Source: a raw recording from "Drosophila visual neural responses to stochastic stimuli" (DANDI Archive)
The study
The authors altered ion channel expression in single neuron types of the fly motion-detection circuit, and imaged living flies viewing visual stimuli, to ask how the timing of excitatory and inhibitory inputs relates to speed tuning. T4 cells respond to moving light edges, T5 to dark edges; Mi4 is an inhibitory input to T4.

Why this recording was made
It is one of many, and by its label a genetic control (female, Mi4 driver, no manipulation). Two-photon imaging (930 nm) shows T4 and T5 neurons in the optic lobe with GCaMP6f, brighter when calcium rises. Left: fluorescence, fixed contrast. Right: dF/F against each pixel's 25th percentile in this clip, -43.7% (black) to +477.4% (white). The clip is 0 to 59.69 s, raw frames 1-780 of 12762, four averaged per frame (about 0.31 s), with times based on a stated 13 Hz; the file's series header says 3 Hz. Scale, orientation and the stimulus during the clip are not recorded. Frames appear already motion-corrected; 8 strongly shifted raw frames were moved back, so black margins, jumps and edge artefacts are possible. Stripes or uniform flicker are probably stray stimulus light. Bleaching is uncorrected.

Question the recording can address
Does T4/T5 fluorescence change during this first minute, and if so where and when?

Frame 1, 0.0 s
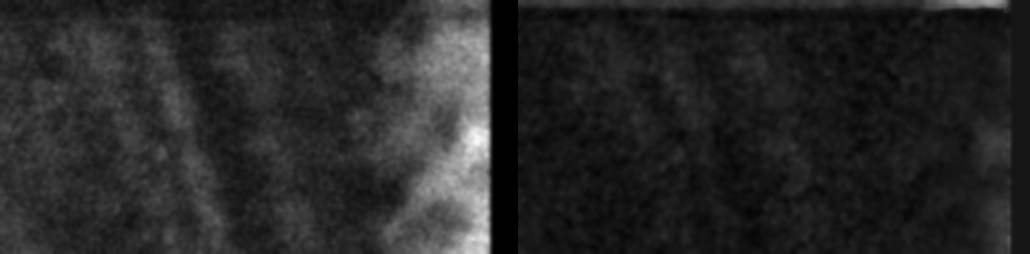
T4 and T5 are the fly's first direction-selective neurons. T4 dendrites collect inputs in the medulla and T5 dendrites in the lobula, and both send axons to the lobula plate, where, from other work, four subtypes preferring different motion directions end in separate layers. Each dendrite compares signals from neighbouring points in visual space: excitation and inhibition arriving with different delays and positions add up strongly for motion one way and cancel for the other. Mi4 supplies delayed inhibition to T4, so its timing should help set which speeds T4 prefers. The study alters channels in such neurons; this fly, with Mi4 unmanipulated, provides the normal reference.

GCaMP6f reports calcium, which rises when these neurites depolarise and voltage-gated calcium channels open. Labelled neurites form a slender oblique band, dimmer patches on both sides and a much brighter mass at one edge. These are probably neuropil layers and a denser region of arbors or cell bodies, but I cannot assign them without orientation. Brightness here mixes expression, neurite density and resting calcium, so the bright mass need not be active. Relative to baseline, most of the tissue is quiet, with only faint elevations along the band and in nearby patches; the bright upper rim is probably a motion-correction edge.

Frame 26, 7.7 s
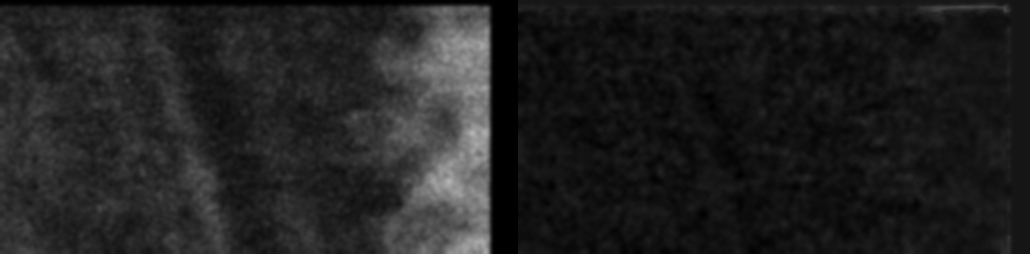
The T4/T5 neurites give one brief, weak response and then settle to a quiet state. Calcium in most neurites is still rising at 0.0 s, peaks at about 0.6 to 0.9 s, when the strips gain roughly a quarter to a third over baseline, and is back at rest by about 1.5 s; the band gains least. The margin of the bright mass behaves differently: it fades smoothly by about a quarter over some seven seconds, while the mass's interior loses about a tenth.

The short response is probably voltage-gated calcium entry driven by a visual event or by the start of laser scanning, ended as pumps and exchangers take over. Its fall is close to GCaMP6f's own decay, so the input was probably short. The slow loss in the mass is much longer than that decay; lingering calcium, early bleaching of the brightest tissue and a small focal drift could each produce it. The apparent flash in the mass at 4.9 s comes with a sideways jump of the tissue and is not a response, and the thin dark line beside the band at 7.7 s probably reflects shift rather than inhibition. From 1.5 s to 7.7 s no new response appears.

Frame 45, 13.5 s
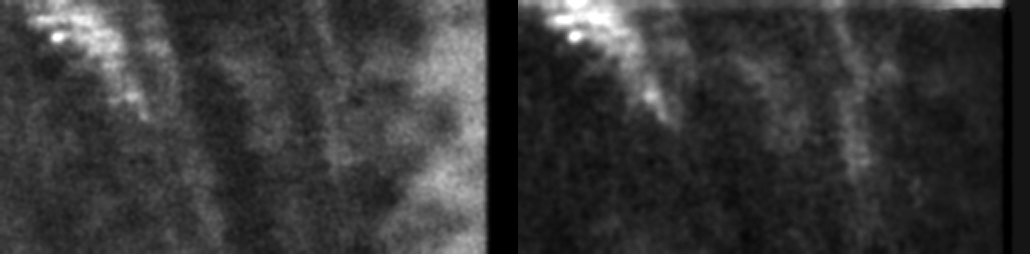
The T4/T5 neurites now respond in sequence, with different groups raising calcium at different times. From about 8.6 to 10.5 s, a stretch of the oblique band nearly doubles its signal, and faint, thin processes beside it brighten; most of this fades by 11.7 s. By 12.3 to 12.6 s, activity appears instead on the side of the band facing the bright mass, in two parallel strips: a broad, diffuse one next to the band and a slimmer, stronger one closer to the mass. By 13.5 s both are active farther along their length, and a much stronger response with bright puncta has arisen in a strip on the band's other side within about a second, while the band itself rises moderately beside it.

Such confined, switching patterns argue against stray light or bleaching, and new structures appear with little tissue shift. Probably, moving edges depolarise retinotopic groups of cells, opening calcium channels; the puncta may be axonal boutons. Some of the parallel strips could be lobula plate layers, in which adjacent layers are known to serve opposite directions [PMC7069908], but the unrecorded stimulus leaves this untested. The bright mass changes much less, supporting dense expression as its main source of brightness.

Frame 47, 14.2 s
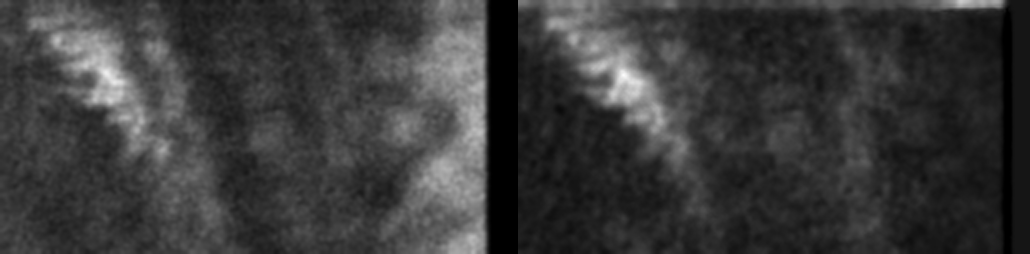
The response is now travelling along the T4/T5 neurites rather than simply switching on and off. In the strongly active strip, the brightest puncta at one end fade over about 0.6 s while calcium peaks farther along, and a faint front reaches tissue that was quiet at 13.5 s. The patch on the band's other side shrinks to its far end in the same direction, and the strip nearer the bright mass dims, leaving a weak signal that extends farther along it.

This is probably a moving edge crossing the visual field: neighbouring columns are depolarised in turn, while calcium entry falls behind the edge and clearance takes over. A shared direction in separate strips fits parallel retinotopic maps, though not necessarily the same preferred direction. The comb-like fingers projecting from the active strip are probably branches or terminals of successive columnar cells. Tissue movement is a weaker explanation, because the bright mass stays nearly in place, but a focal change could contribute.

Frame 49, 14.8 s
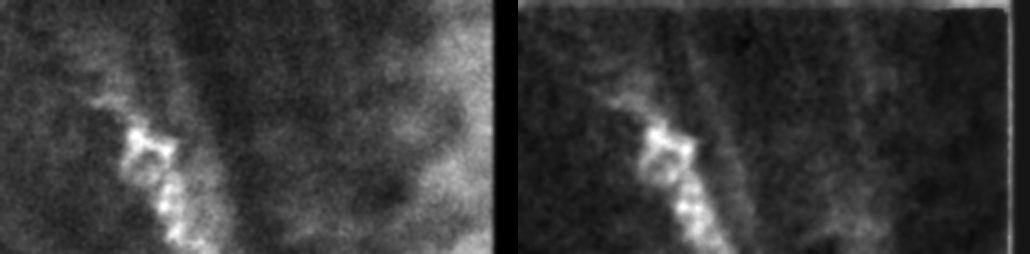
The calcium wave has moved on along the T4/T5 strip, and successive groups of neurites are still being recruited. By 14.5 s the comb-like processes where it was strongest are dimming, while compact puncta farther along brighten sharply. At 14.8 s those puncta remain in place, a loop of neurite or boutons beside them has filled in, and the stretch ahead, only faintly active at 14.2 s, is now strong. Fixed puncta with new ones lighting ahead argue for sequential activation rather than a sliding tissue.

The oblique band beside the active strip takes part as well: its far end rises from near rest at 14.2 s to well above baseline at 14.8 s, though less than half as strongly as the strip. The weak signal in the strips nearer the bright mass also shifts toward the same end, which supports parallel retinotopic maps driven by one moving edge. Probably each column's excitation outruns its delayed inhibition briefly, opening calcium channels, and then calcium clears within about half a second behind the front. The loop may be boutons around an unlabelled profile. The dark gap between strip and band probably includes a small tissue shift.

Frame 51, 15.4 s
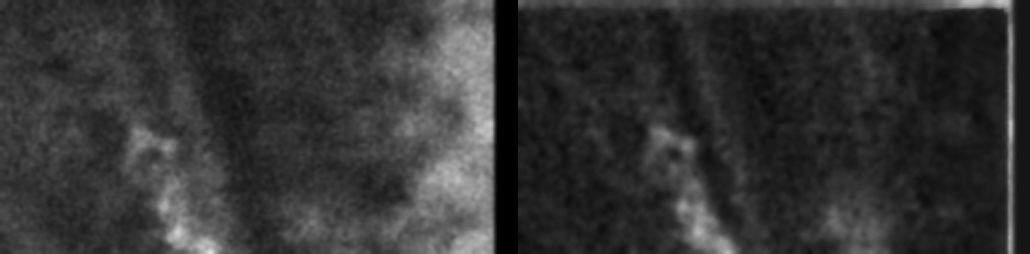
The T4/T5 strip is now moving from recruitment to recovery, with calcium falling in roughly the order in which it rose. By 15.1 s the comb-like processes have almost gone and the loop is fading, while puncta at the far end stay bright. By 15.4 s the far end has weakened too but remains the strongest part, and no further group lights up in this strip.

This is probably the trailing side of the wave: the edge has passed these columns' receptive fields or the stimulus has stopped, so depolarisation ends, calcium channels close, and pumps and exchangers take over. A loss of more than half the signal in about 0.6 s is close to GCaMP6f's own decay, so the neurons may have switched off faster than the fluorescence shows.

The two strips nearer the bright mass peak at this same end at about 15.1 s, slightly later, and are just starting to fall by 15.4 s. Their wave had started about a second earlier at the other end, so the same front takes about 2.5 s to run along them, against about one second in the strip beyond the band. Probably one edge drives maps that are offset or differently stretched, rather than cells with an unrelated response.

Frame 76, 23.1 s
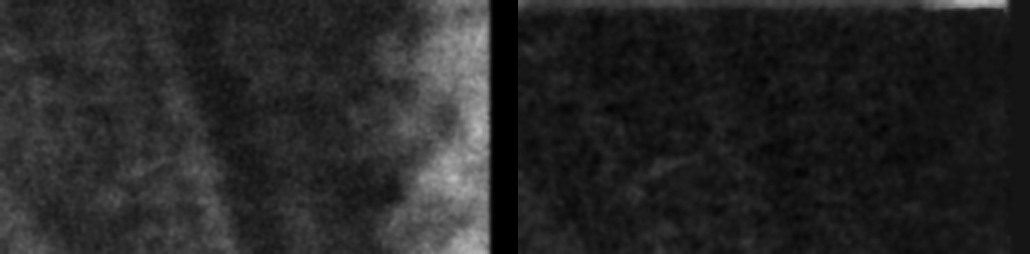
The T4/T5 neurites have returned to rest, and a single fine process has begun to raise its calcium. The puncta, the loop and the strips nearer the bright mass are back at about their earlier level by 16.6 s, so any difference in their time courses lasted little more than a second. Pumps and exchangers cleared the calcium without a lingering plateau, which suggests that excitation stopped rather than waned. The bright mass keeps its brightness throughout, again fitting dense expression.

About four and a half seconds of near-silence follow. The oblique band's slight elevation around 19 to 20.6 s is barely above noise and could be tissue shift. The quiet probably reflects a stimulus pause, or motion that these cells do not prefer or that lies outside their receptive fields.

From about 21.2 to 21.8 s a thin process crossing the formerly active strip toward the band rises above noise, and it stays raised, most clearly at 23.1 s. It is probably one neurite or a few neighbours driven by sustained weak or local input, and too faint to call a new wave.

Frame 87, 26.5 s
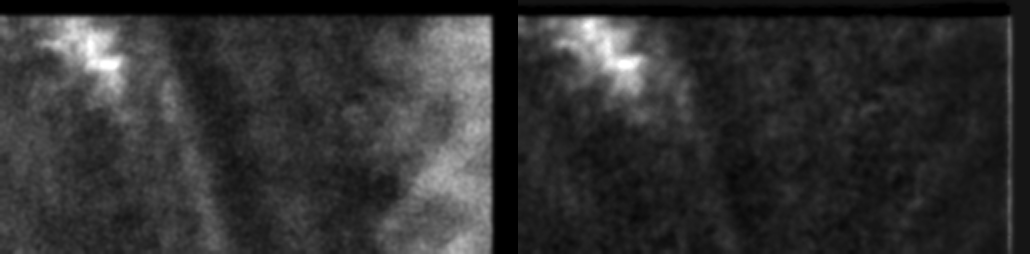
The T4/T5 neurites have begun a second strong response. The fine process seen at 23.1 s stays weakly active and is still visible, reaching the band, at 25.5 s, so its cells receive input for several seconds. At 24.6 s calcium rises weakly in the two strips between the band and the bright mass, and by 25.2 s it extends farther along. By 25.5 s a patch on the band's other side and a short stretch of the band itself are active, and by 26.5 s that patch has become a dense, branching cluster of bright neurites.

Weak activity in the strips nearer the mass, then strong activity across the band at the same end, is the order seen at 12.3 to 13.5 s. This probably reflects a similar moving edge sweeping the field the same way, with depolarisation opening calcium channels in successive cells, but two events cannot establish a repeat.

Tissue movement blurs 25.8 and 26.2 s and explains the streak along the bright mass. A focal change may add to the cluster's brightness, but the band and mass keep their form, favouring a calcium rise.

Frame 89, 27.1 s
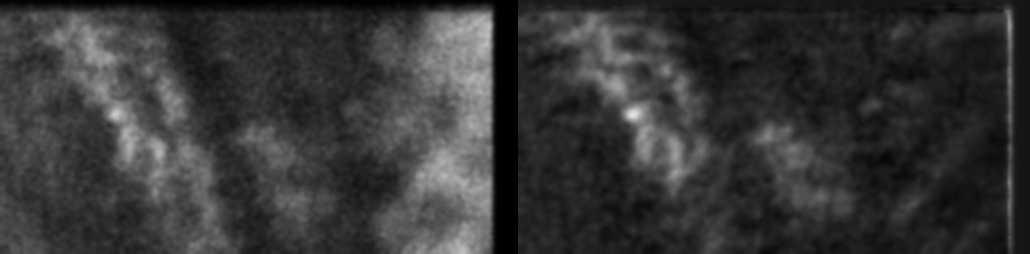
The second response is now travelling along the T4/T5 neurites, as the first did and in the same direction. The dense cluster active at 26.5 s loses much of its calcium in about 0.6 s, while activity spreads along the same strip. By 26.8 s it reaches neurites that were quiet, and by 27.1 s a compact punctum and two finger-like processes beyond it are strongest, with a nearby stretch of the band also elevated. The branching pattern breaks up as its parts switch off at different times, which a focal change alone would not easily produce.

In the diffuse strip between the band and the bright mass, a clear patch appears by 27.1 s well beyond the part that was active at 24.6 to 25.2 s, which has meanwhile faded. Its neurites are therefore also recruited in turn, more slowly than those across the band, and the same edge is probably reaching their neighbours. Probably that edge depolarises successive columns, with calcium clearance following behind. The faint line along the bright mass's edge is more likely tissue shift.

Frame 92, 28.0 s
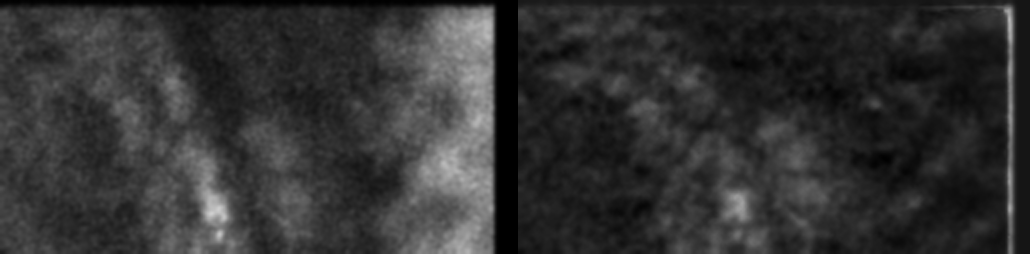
The wave has reached the far part of the T4/T5 field, and calcium is already falling behind it. By 27.4 s the compact punctum and finger-like processes are fading, neurites around a dark profile have become active, and new puncta appear farther along, one within the oblique band. That band punctum peaks near 27.7 s and is still the strongest signal at 28.0 s, when most of the trailing branches are well below their peaks.

The strip beyond the band falls to about a quarter of its peak in about 1.2 s, a little more slowly than after the first wave, while the end of the band has lost only about a fifth by 28.0 s. This is probably the same process in the strip, with each column depolarising briefly as an edge passes and GCaMP6f decay prolonging the tail. The band's end may still be receiving input. The ring may be boutons around an unlabelled profile.

The strip nearer the bright mass fades more slowly, with its activity shifting the same way, consistent with parallel maps. Tissue movement at 27.4 and 27.7 s distorts fine detail, but the band punctum persists after the tissue settles, favouring real calcium.

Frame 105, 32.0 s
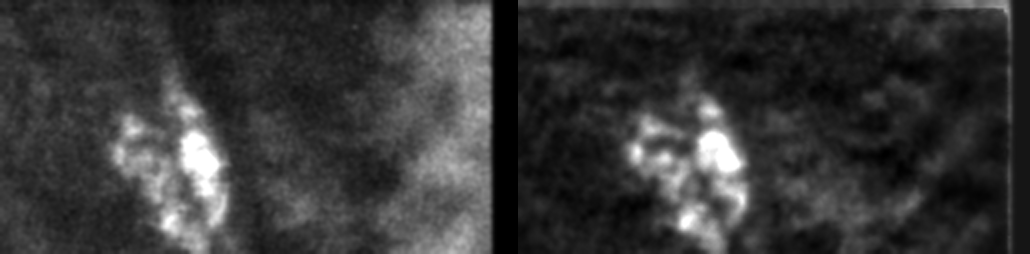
The T4/T5 neurites have finished their second response and begun a third, with a different pattern. Calcium in the band's punctate stretch lingers, falling to half only after about two seconds and to little by 31.4 s. The neighbouring strips also keep a weak tail until about 30 s. This exceeds GCaMP6f's usual decay, so weak input probably continued or these neurites clear calcium slowly.

At 31.7 s strong activity starts abruptly at the end of the strips where the second wave finished. By 32.0 s that half of the band is intensely active, alongside a parallel row of puncta and loops in the strip beyond it, while the other half is still near rest. The band's next neurites rise between 31.7 and 32.0 s, so activity is already extending along it. The strips nearer the bright mass rise only weakly, with no clear lead, unlike the previous two responses.

Probably a different motion direction or edge polarity now drives the band's cells strongly, opening calcium channels in their terminals. If the strips are lobula plate layers, such switching would be expected, but the stimulus is unknown. The field jumps at 31.7 and 32.0 s, but that hardly explains so confined a rise.

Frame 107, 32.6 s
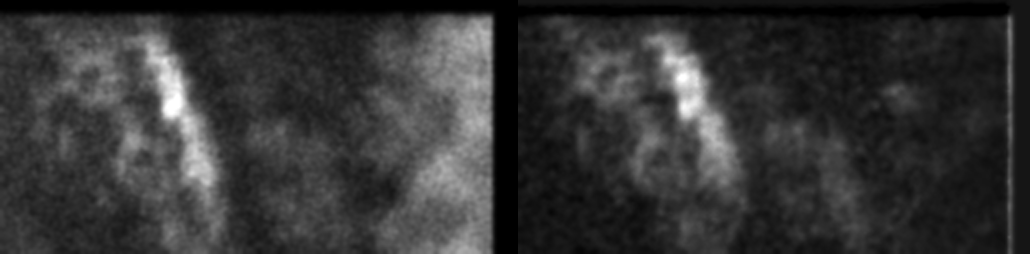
The third response is a travelling wave too, and calcium moves along the T4/T5 band in the direction opposite to the first two waves. The stretch that was most intense at 32.0 s weakens by 32.3 s as activity extends into band neurites that were nearly quiet, and by 32.6 s these newly recruited neurites are the strongest. In the parallel strip the puncta and loops lose most of their calcium, while a faint ring of neurites appears farther along in the same direction.

This is probably an edge driving neighbouring columns in turn, with calcium channels closing and clearance starting behind it. A reversed order of recruitment points to motion the other way across the same map. Matching progress in both strips fits aligned retinotopic maps, although the band now responds more strongly than its neighbour. The strips nearer the bright mass stay weak and diffuse. Tissue movement or defocus probably softens the loops at 32.6 s, but the bright mass stays nearly in place, so sliding tissue cannot readily explain the handover along the band.

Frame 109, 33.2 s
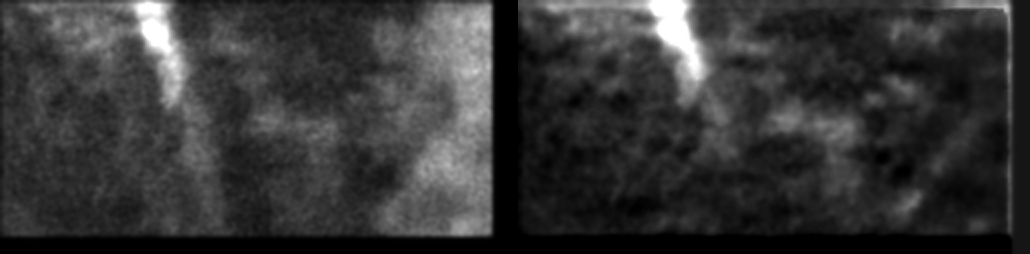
The wave along the T4/T5 band is now leaving the imaged field, with calcium falling steadily behind it. At 32.9 s the stretch recruited by 32.6 s is stronger still, and its neighbours nearer the field's edge have joined it. By 33.2 s the peak lies at that edge, while the opposite half of the band is close to rest. Band terminals farther along, out of view, are probably being recruited next. dF/F is inflated near the shifted rim, but raw fluorescence is intense there too.

In the parallel strip, the trailing ring of neurites is lost first, then the leading ring brightens briefly and dims. This order matches an edge driving aligned columns in turn, with calcium entry ending as each is passed. The band's response is larger and longer, perhaps reflecting a better match to its motion preference.

The strip nearer the bright mass firms into a modest patch by 33.2 s, probably a late, weaker response, though tissue shift blurs this frame.

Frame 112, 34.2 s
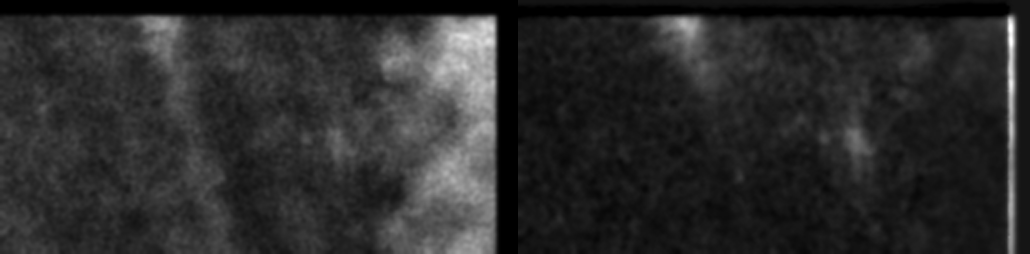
The T4/T5 band is recovering while the strips nearer the bright mass give a small, late response. Calcium in the band falls from the trailing end toward the field's edge, and by 34.2 s only a weak signal remains there. This is probably calcium channels closing and clearance taking over after the edge has passed. Part of the peak is lost from view as the frame shifts, but the band that remains visible dims too. Most of its signal goes within about a second, far faster than the three-second tail after the second response. That makes slow clearance throughout the band less likely and favours continued weak input then, although different terminals may be involved.

In the strips nearer the mass, a punctum and fine branches sharpen by 33.5 s. The half nearer the band fades first, leaving one short process active toward the bright mass at 34.2 s. Its neurites therefore switch off in turn, probably through different receptive-field positions. The part of the bright mass nearest the wave's exit also gains about a quarter in brightness by 34.2 s, so some of its neurites or cell bodies may take part weakly, although a focal change could contribute.

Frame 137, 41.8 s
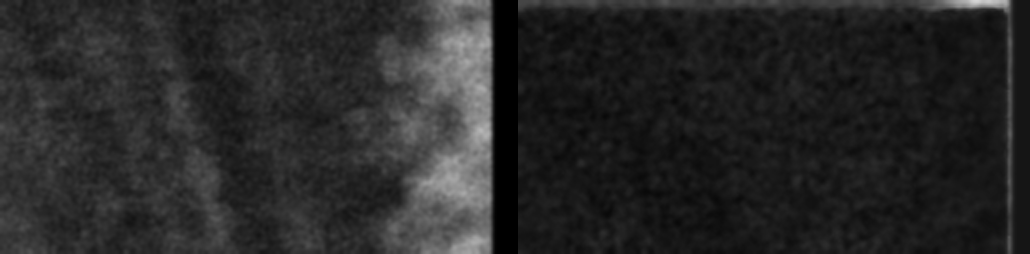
The T4/T5 neurites finish the third response, give one weak, scattered response, then fall silent. At 34.5 to 34.8 s the slim strip closest to the bright mass lights along its length up to the field's border, more than a second after the band's peak left there, so the third wave ends in this strip. By 35.4 s calcium is back near baseline in the band and low in the strips nearer the mass, while a faint slender line appears outside the strip beyond the band. By 36.6 s that line holds a small punctum and a diffuse trail. The end of the band opposite the third wave's exit is slightly raised, as are a spot at the field's border and the slim strip near the mass. All this is largely gone by 38.2 s.

The strips rise only modestly, with no clear travelling front. This probably reflects weak excitation, such as a stimulus poorly matched to these cells' preferred motion, or a wave passing mostly outside the imaged field. The thin lines along the band at 39.4 and 40.6 s could be tissue shift.

By 41.8 s the neurites are at rest, while the bright mass stays bright. As after the first response, calcium does not linger, which suggests a stimulus pause or ineffective motion.

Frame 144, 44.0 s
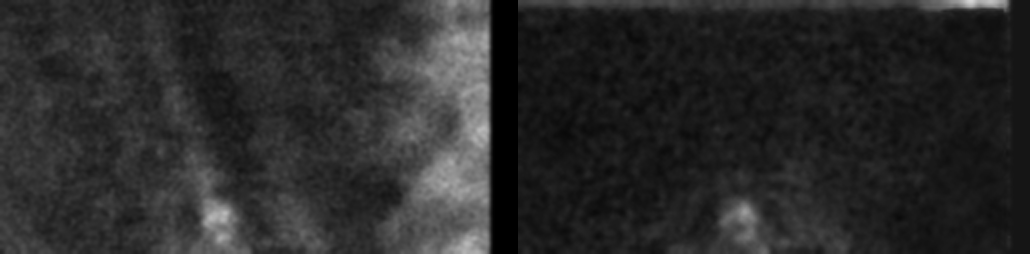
The T4/T5 neurites stay at rest until 43.7 s, then start a fourth strong response within about 0.3 s. By 44.0 s a compact cluster of band terminals, with two or three bright puncta, has sharply raised its calcium where the band meets the field's border. Faint signals flank it, including in the strip nearer the bright mass, which this time shows no visible lead. The rest of the band remains quiet and the bright mass is nearly unchanged, so stray light or a focal change is unlikely to explain so local a rise. The thin line that flickers along the band beforehand is probably tissue shift.

Probably an edge has just entered the receptive fields of cells at this end of the map: excitation briefly outruns inhibition and opens calcium channels. So abrupt a start after over five seconds of near-silence suggests a pause in effective motion rather than fatigue. Whether calcium will spread along the band cannot yet be judged.

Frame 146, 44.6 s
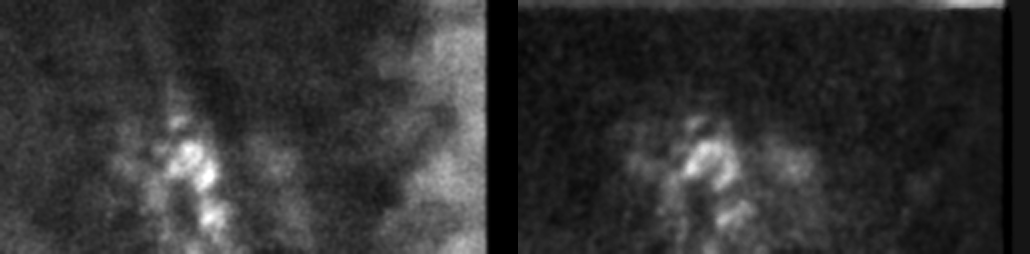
The fourth response is now clearly a travelling wave along the T4/T5 band. By 44.3 s the first cluster has strengthened, while band neurites ahead of it and branches on both sides have begun to raise their calcium. By 44.6 s the first cluster is dimming, the neurites ahead form an intense arch, and a small punctum has lit farther on. The front extends mostly in the first 0.3 s; after that, the newly recruited neurites mainly fill in.

Probably an edge depolarises columns in turn, each opening calcium channels before its delayed inhibition catches up. GCaMP6f's rise time may make the front look ahead of the peak. The arch may be boutons around an unlabelled profile.

The strip nearer the bright mass gains a moderate patch by 44.3 s, which holds its place as the part behind weakens. This broadly fits aligned maps with weaker drive. The field shifts slightly, but far less than the activity advances.

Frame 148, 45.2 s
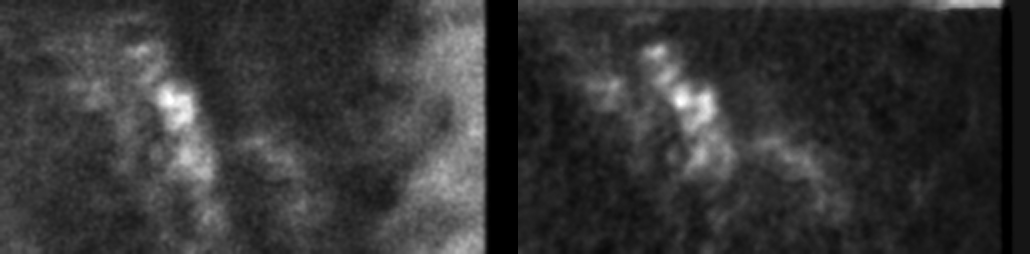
The fourth calcium wave keeps advancing along the T4/T5 band, now with a clear handover from neurites behind to those ahead. By 44.9 s compact puncta brighten within and just beyond the arch, and a faint spot appears farther on. By 45.2 s the arch is dimming, the first cluster is well down from its peak, the strongest activity has moved to the next group, and that faint spot has become a distinct punctum. Probably an edge is depolarising successive columns, with calcium clearance following behind. The early, faint signal ahead could be weak excitation before the edge reaches the receptive-field centre.

In the strip on the band's other side, calcium appears farther along in the same direction as its trailing part fades, consistent with aligned maps. The diffuse strip nearer the bright mass follows as well: its middle part reaches its maximum at about 45.2 s, close to the band's time there, while the part behind is still fading. That slow fade turns its patch into a thin, oblique signal with weak activity trailing back. The part farther along is still near rest, so its front has not yet run ahead or fallen clearly behind. Tissue movement distorts detail at 44.9 s, but the handover persists afterward.

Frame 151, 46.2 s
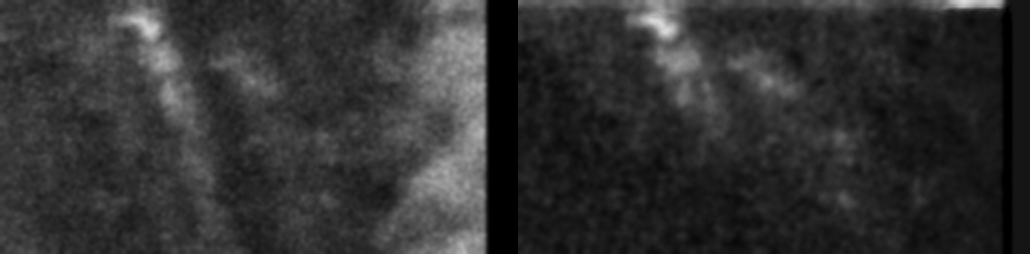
The fourth calcium wave has reached the end of the T4/T5 band near the shifted rim, where the third wave left, and calcium is falling behind it. By 45.5 s the arch has faded while three compact puncta ahead are intense, and another has lit beyond them. At 45.8 s all of these weaken together, partly because tissue movement or defocus blurs them. By 46.2 s only the leading neurites have brightened again, while those behind keep dimming. This is probably an edge passing out of the trailing columns' receptive fields, ending calcium entry there.

The strip on the band's other side returns close to rest by 46.2 s. In the diffuse strip nearer the bright mass, the oblique signal fades and a separate patch appears farther along, faintly at 45.8 s and clearly at 46.2 s. Its neurites therefore keep advancing in the band's direction, more weakly and now behind the band's front. The bright mass stays in place, favouring new recruitment over tissue sliding.

